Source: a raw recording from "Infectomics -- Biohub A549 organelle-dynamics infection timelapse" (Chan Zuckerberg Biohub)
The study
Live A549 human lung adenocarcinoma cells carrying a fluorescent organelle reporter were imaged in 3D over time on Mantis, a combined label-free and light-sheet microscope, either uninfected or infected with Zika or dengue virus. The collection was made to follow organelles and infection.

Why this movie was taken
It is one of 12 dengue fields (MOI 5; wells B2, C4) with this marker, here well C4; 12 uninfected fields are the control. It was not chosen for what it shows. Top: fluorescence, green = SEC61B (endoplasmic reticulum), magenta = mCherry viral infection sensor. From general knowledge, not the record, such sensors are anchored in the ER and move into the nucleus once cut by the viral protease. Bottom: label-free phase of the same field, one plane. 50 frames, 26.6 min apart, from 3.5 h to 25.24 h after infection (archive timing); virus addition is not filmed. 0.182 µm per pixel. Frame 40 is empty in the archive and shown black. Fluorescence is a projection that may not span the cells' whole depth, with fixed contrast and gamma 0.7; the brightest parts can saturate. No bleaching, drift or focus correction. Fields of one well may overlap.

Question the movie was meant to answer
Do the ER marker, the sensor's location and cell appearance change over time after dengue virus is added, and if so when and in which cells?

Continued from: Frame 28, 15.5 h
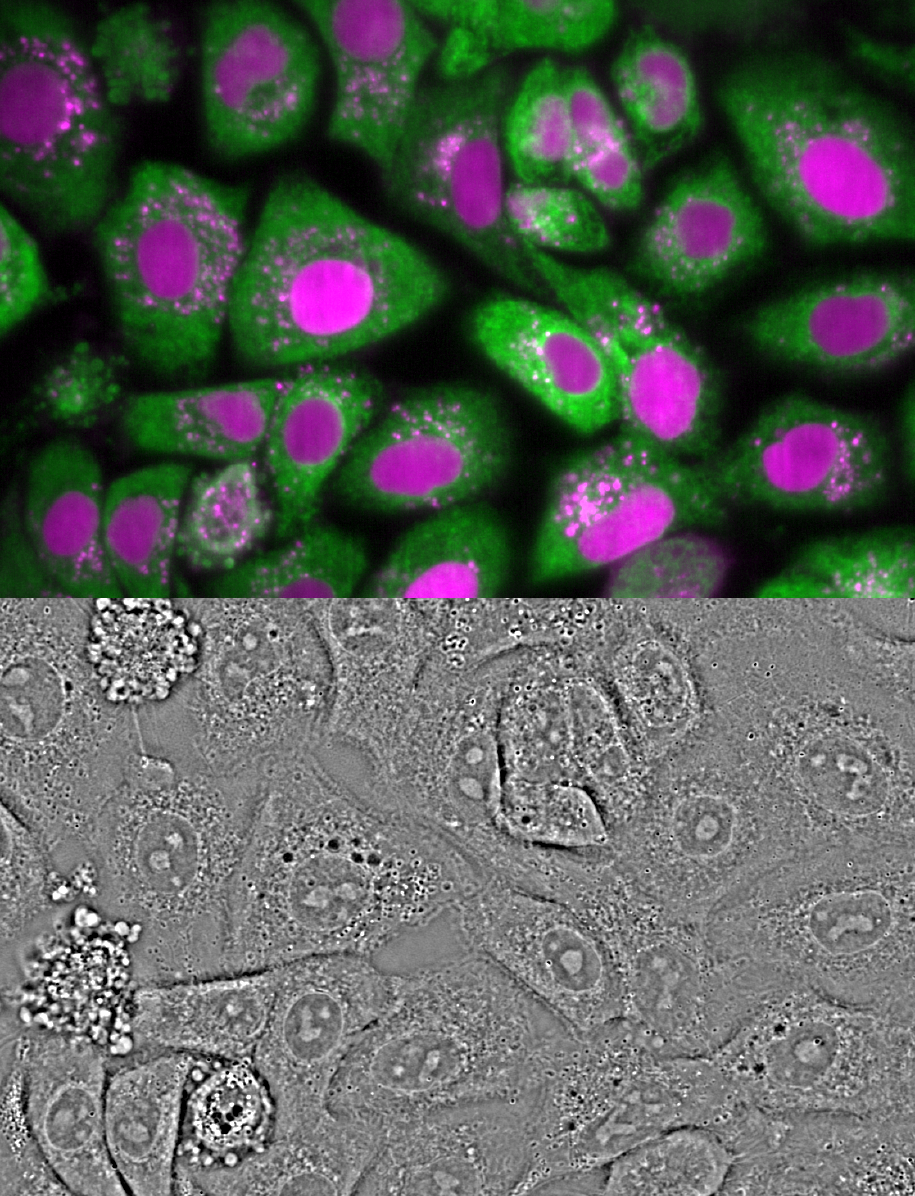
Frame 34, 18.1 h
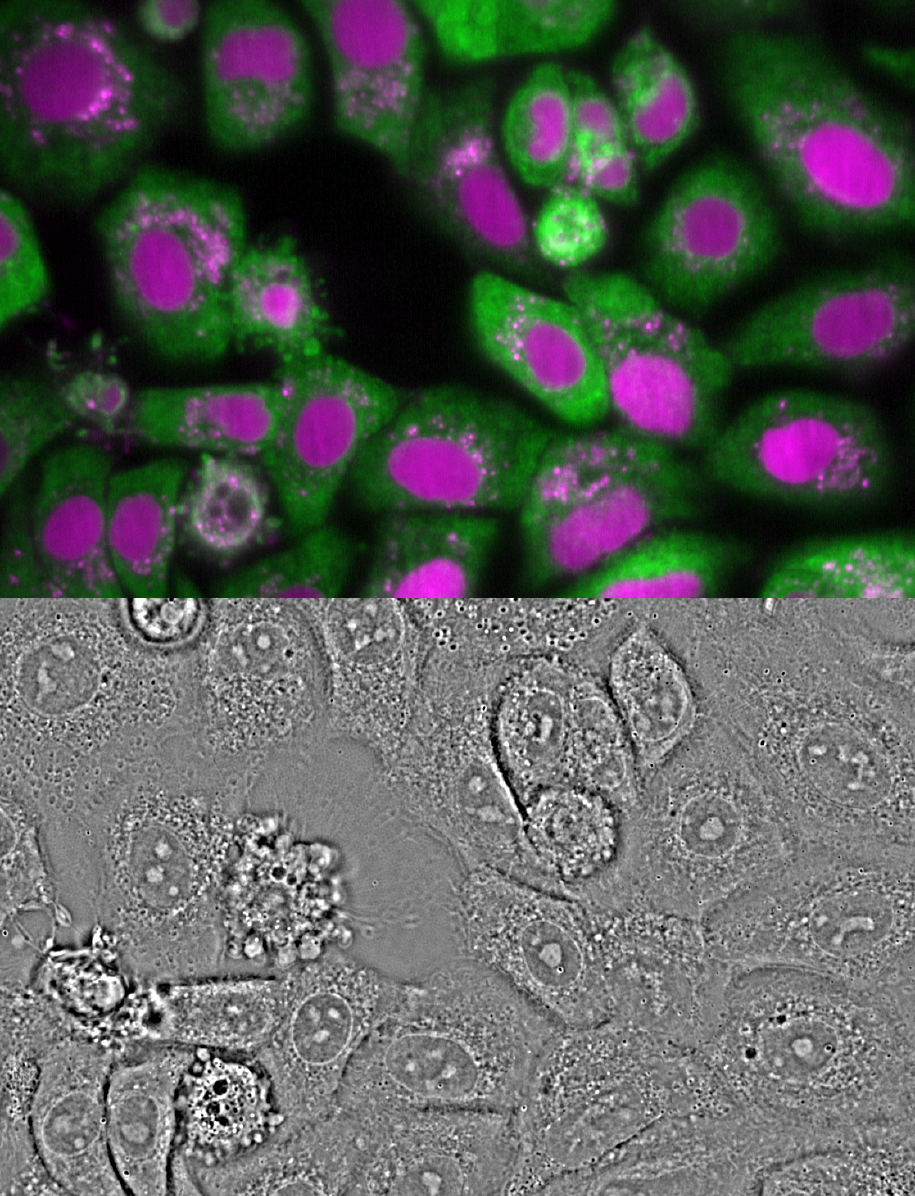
The central vacuolated cell, which had one of the strongest nuclear sensor signals, now dies. It stays spread, with nucleus and nucleoli intact, until 17.7 h. By 18.1 h it has pulled off the substrate into a blebbing mass beside its left neighbour, its sensor confined to a small, bright core, probably a condensed nucleus. Collapse within one 27-minute interval without a gradual SEC61B change suggests apoptosis, plausibly driven by infection. Bright nuclei are therefore not spared, yet several equally filled ones persist, so sensor level still predicts death poorly.

The earlier dead cells shrink further, and each shows a compact sensor body again, the left one at 15.9 h and the upper-left one by 16.8 h. Their nuclei had probably condensed and moved in and out of the imaged depth rather than lost all their sensor.

A small, SEC61B-rich cell in the upper cluster, a daughter of the 10.6 h division, rounds up by 15.9 h and stays granular without dividing, favouring stress or death over mitosis. The vacuole-packed cell still blebs. The lower-edge cell flattens and regains a sensor-filled nucleus by about 16 h, consistent with mitotic exit, though no sister is identifiable. Most survivors keep filled nuclei and continuous SEC61B.

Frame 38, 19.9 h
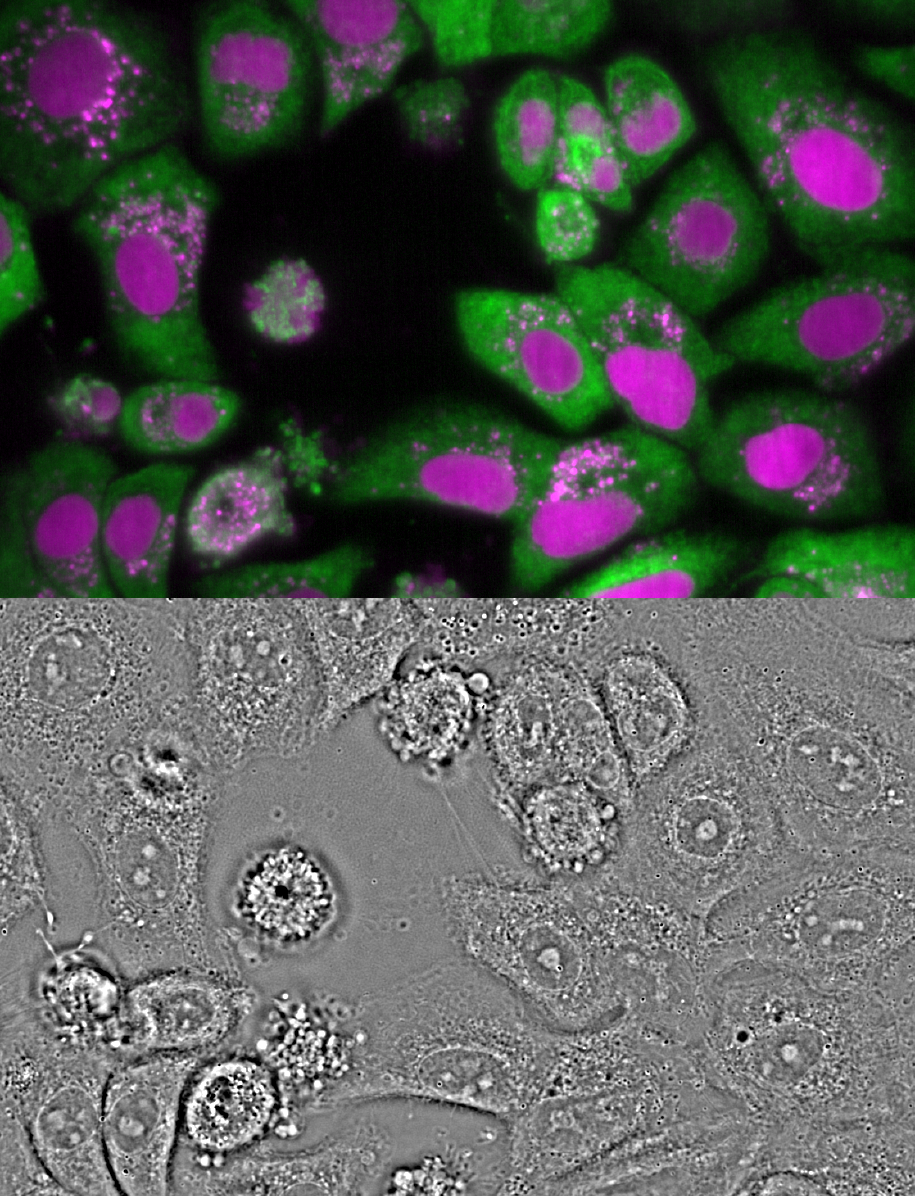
Three more cells die, so loss is accelerating: two were gone by 15.5 h and one more by 18.1 h. The cell left of lower centre becomes a blebbing mass between 18.6 and 19.0 h, the lower-edge cell with a bright nucleus shrinks by 19.5 h, and the cell beside the upper cluster collapses by 19.9 h, leaving retraction fibres. Each still had a smooth, filled nucleus one frame earlier, suggesting a fast execution step after a long, variable delay.

The central cell that died earlier shows the sequence: its bright core splits into pieces by 18.6 h, a sensor-rich body protrudes by 19.0 h, and only faint sensor remains by 19.5 h. Nuclear fragmentation strengthens the case for apoptosis; the loss probably reflects membrane rupture or shedding of that body.

Dengue is a plausible trigger, but several of the brightest nuclei survive. The vacuole-packed cell and the small SEC61B-rich cell persist, and spread survivors keep continuous SEC61B.

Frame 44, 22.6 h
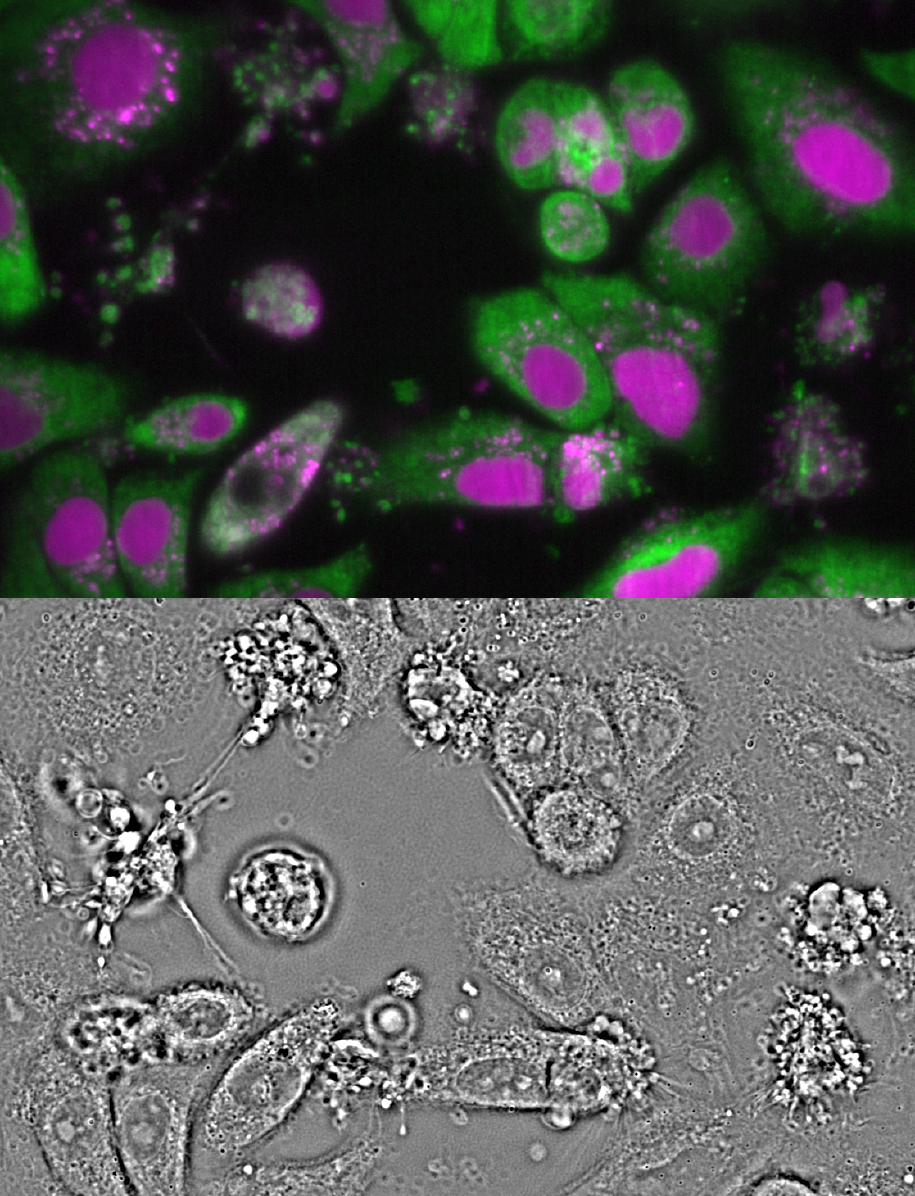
Five more cells die, about the same pace as before but drawn from fewer survivors. The upper-left cell with a double or lobed nucleus collapses by 20.4 h; the left cell and two right-hand neighbours by 21.2 h (one frame is missing, so this bound is looser); and the lower-centre, puncta-rich cell by 22.6 h. Each looked spread, with a filled nucleus, in its last intact frame, again suggesting rapid, apoptosis-like execution. One right-hand cell keeps a condensed sensor body that becomes lobed by 21.7 h, while little sensor is visible in its lower neighbour, through leakage or because the condensed nucleus lies outside the imaged depth. An earlier blebbing mass turns smooth and swollen by 22.6 h, perhaps secondary necrosis.

The vacuole-packed cell instead stops blebbing and spreads into a spindle. Its nucleus still excludes sensor, so it may have little protease or a late infection. The small SEC61B-rich cell stays round, and several brightly filled cells survive with continuous SEC61B.

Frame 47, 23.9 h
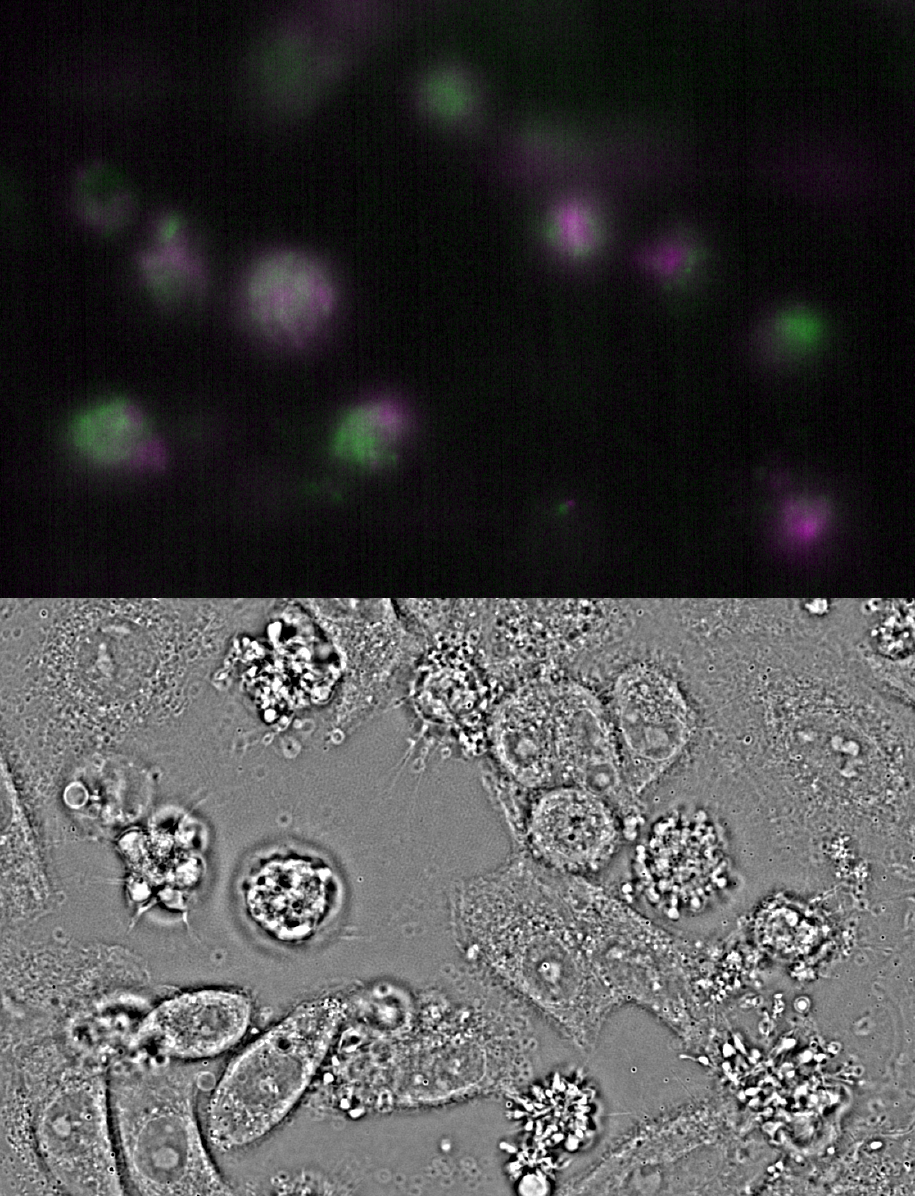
One more cell dies, while survivors mostly hold steady. The moderately sensor-filled cell right of centre is spread with a smooth nucleus at 23.0 h, and by 23.5 h is a shrunken, blebbing mass, again rapid, apoptosis-like execution. The puncta-rich lower-centre cell, dying at 22.6 h, pulls away from its brightly filled neighbour and extrudes a sensor-rich body, probably condensed nuclear material. A further blebbing body at the upper right edge belongs to a cell whose death was not seen. Up to 23.5 h the brightest nuclei survive with continuous SEC61B, and the spindle cell's nucleus still excludes sensor.

The near-total signal loss at 23.9 h is not mass death: phase shows spread cells with intact nuclei and nucleoli, so the fluorescence has probably shifted to a plane above them. Another field of this well dims at the same time. The remaining blurred signal comes mostly from corpses and rounded cells that stand taller. The lower right-hand corpse shows concentrated sensor in this plane, so its condensed nucleus has probably lifted rather than leaked. Survivors' sensor and ER cannot be judged here.

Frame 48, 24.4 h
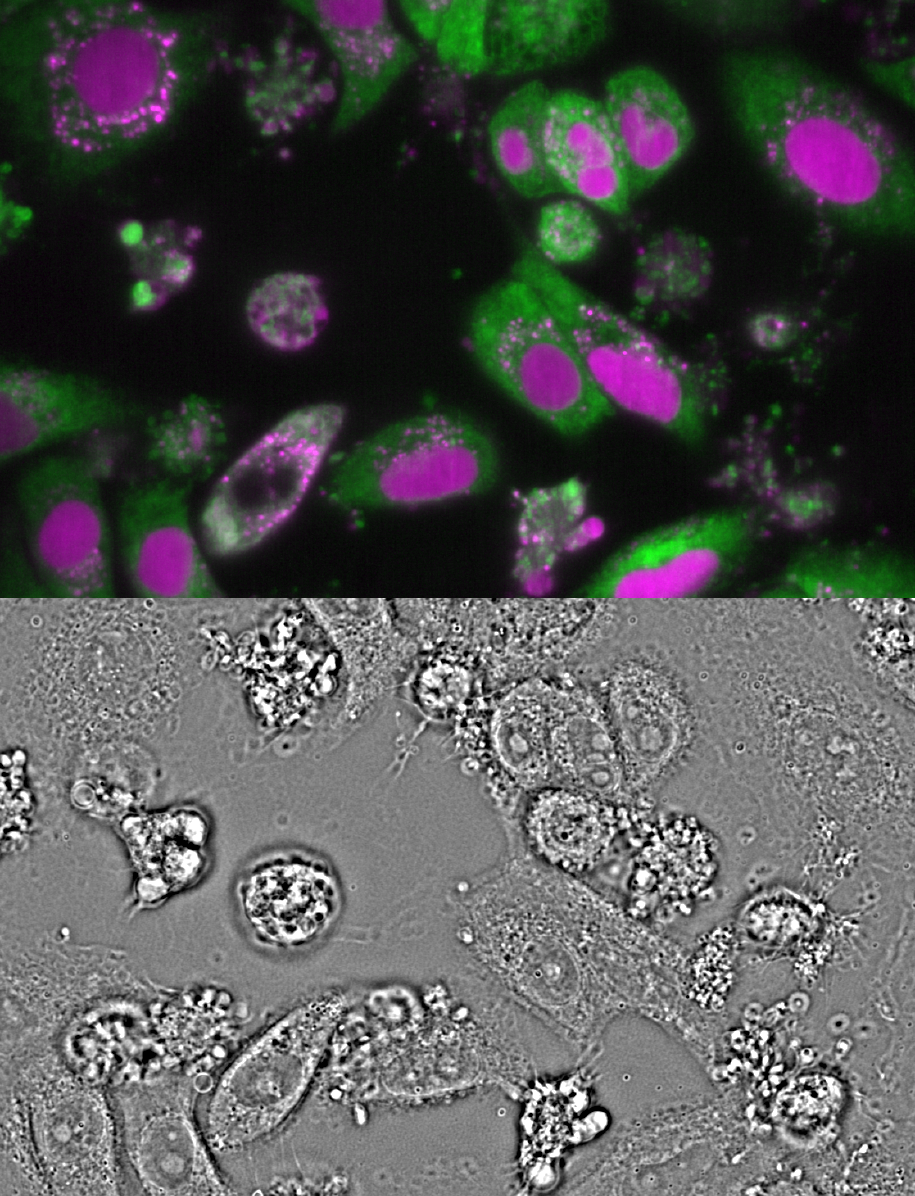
Two more cells die between 23.9 and 24.4 h, while the rest of the spread cells remain intact and sensor-filled. In phase, the smooth oval cell beside the spindle cell becomes a granular, blebbing mass, with only patchy SEC61B, puncta and no filled nucleus at this imaged depth. The spread cell at the left edge likewise contracts into a cluster of blebs. Both fit the same rapid, apoptosis-like execution.

Survivors' nuclei are smooth and full again and their SEC61B is continuous, which confirms that the signal loss at 23.9 h was a focus shift rather than a change in the cells. The lower right-hand corpse shows concentrated sensor only in that shifted plane and little now, so sensor that seems lost from a corpse may simply lie above the usual depth.

The spindle cell still excludes sensor from its nucleus despite abundant puncta. It evidently makes the reporter, so low protease activity remains more likely than missing sensor. The small SEC61B-rich cell stays round and granular, without a distinct sensor-filled nucleus.

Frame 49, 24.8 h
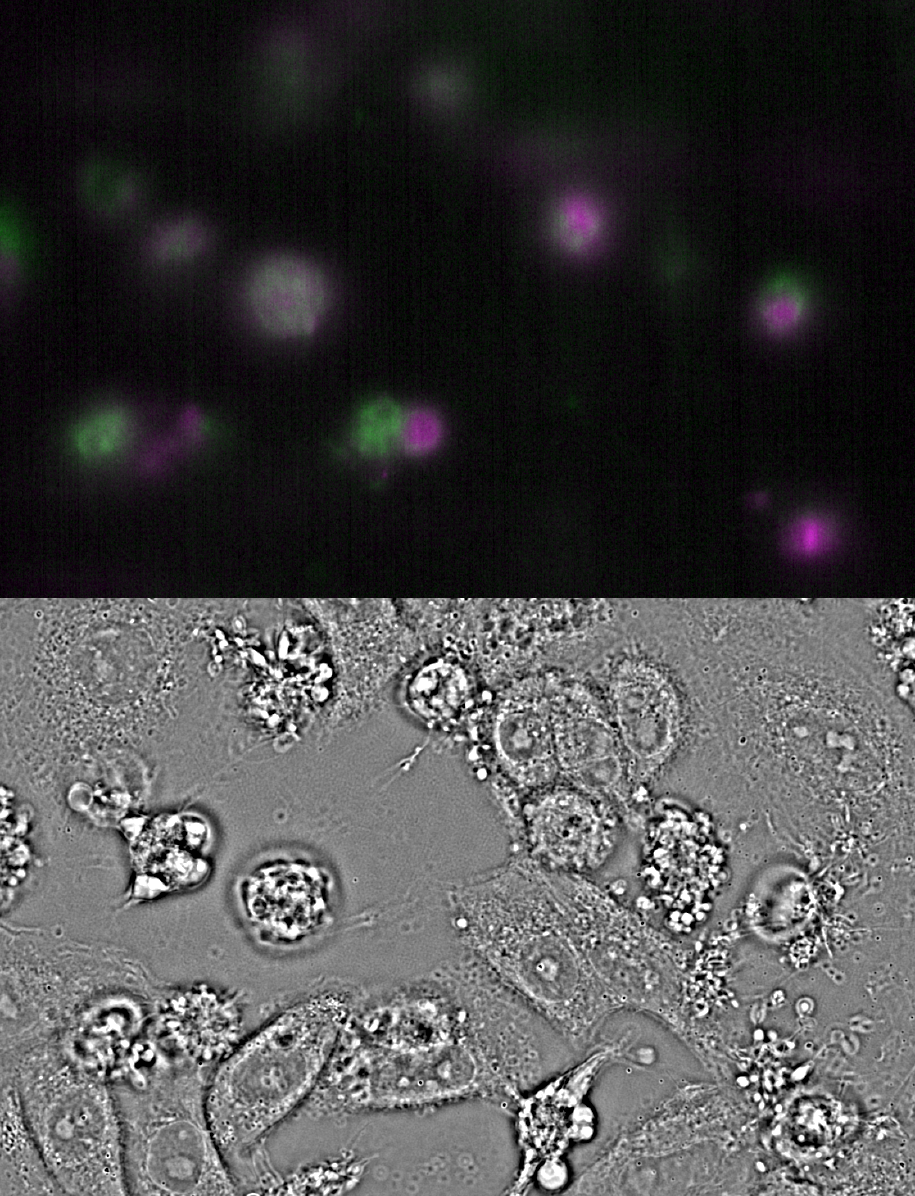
Surviving cells change little over this interval. In phase, the spindle cell, the upper cluster and the large right-hand cell remain spread with intact nuclei and nucleoli, and I see no clear new death. Their near-total fluorescence loss repeats 23.9 h and again reflects an imaged plane above the spread cells, so their sensor and SEC61B cannot be judged.

That plane does show where dying cells keep their sensor. Several tall bodies hold compact sensor, probably condensed nuclei: the lower right-hand corpse, the one above it and the remnant lying over the spread cell beside the spindle. Retention there argues against leakage from at least the lower right-hand corpse. The small, rounded SEC61B-rich cell also shows concentrated sensor, so its apparent lack of a filled nucleus was probably a depth effect. The granular sphere near the centre keeps SEC61B and sensor mixed, without one condensed core.

The right-hand corpse becomes smoother and swollen in phase, possibly secondary necrosis.

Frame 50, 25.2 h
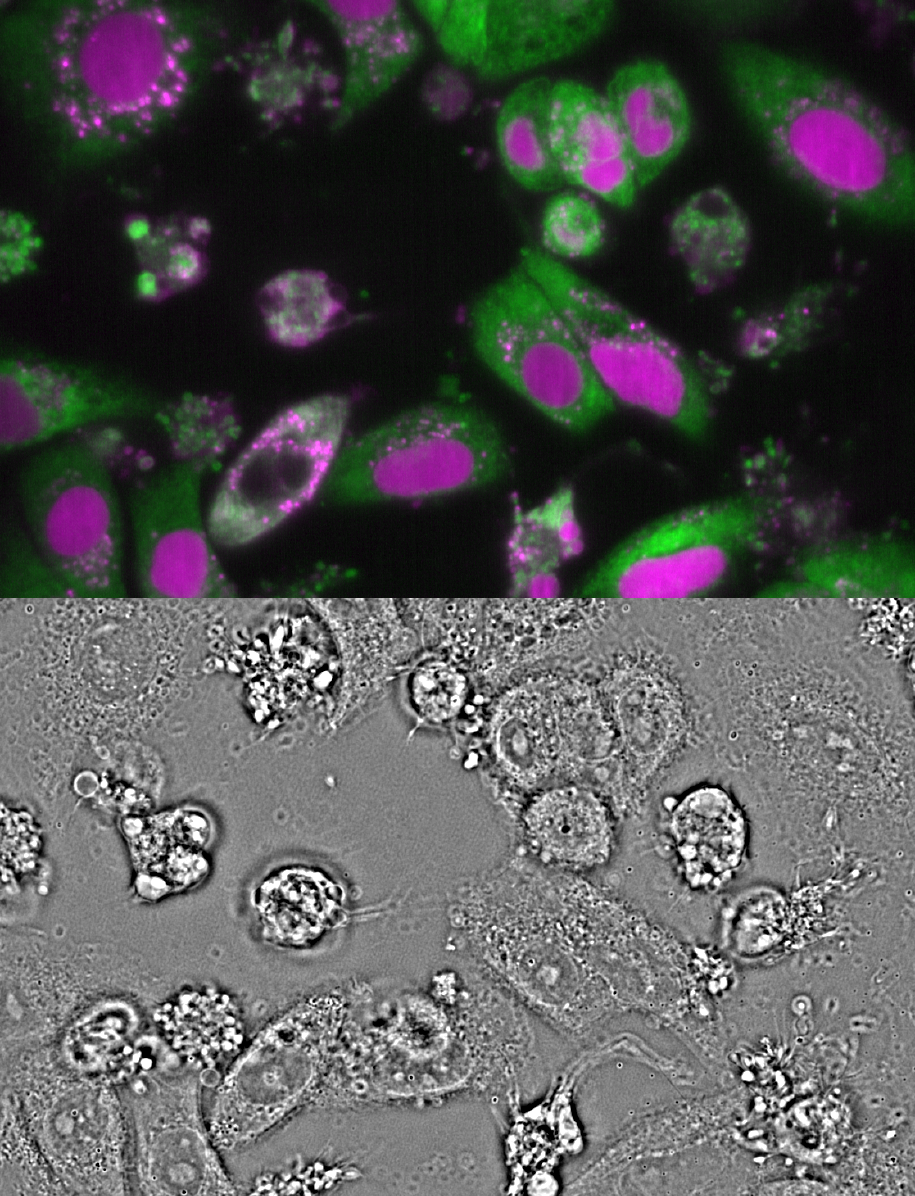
No new death is clear in the last interval, and the surviving cells are still spread, with smooth, sensor-filled nuclei and continuous SEC61B. This confirms that the loss at 24.8 h was again a shift in imaged depth.

The spindle cell remains the exception. Its nucleus is dark, while diffuse sensor mixes with SEC61B throughout its cytoplasm, besides the puncta. Uninfected cells look the same, whereas across the field diffuse cytoplasmic sensor has fallen by about two-thirds relative to SEC61B since 3.5 h. The spindle's sensor therefore appears uncut, which strengthens the case for little protease activity.

Dying cells keep breaking down: the granular corpse below the upper cluster rounds into a smoother body with a large SEC61B-free cavity, possibly secondary necrosis, and the lower-centre corpse carries separate sensor-rich bodies, probably nuclear fragments. The small SEC61B-rich cell stays round, with only weak, patchy central sensor at this depth.

Overall, sensor began entering nuclei at about 5 to 7 h and filled most by 9.7 h, and deaths began near 14.6 h without prior ER collapse. Three uninfected fields filmed over the same hours show neither filled nuclei nor blebbing deaths, so dengue is the likely cause of both.

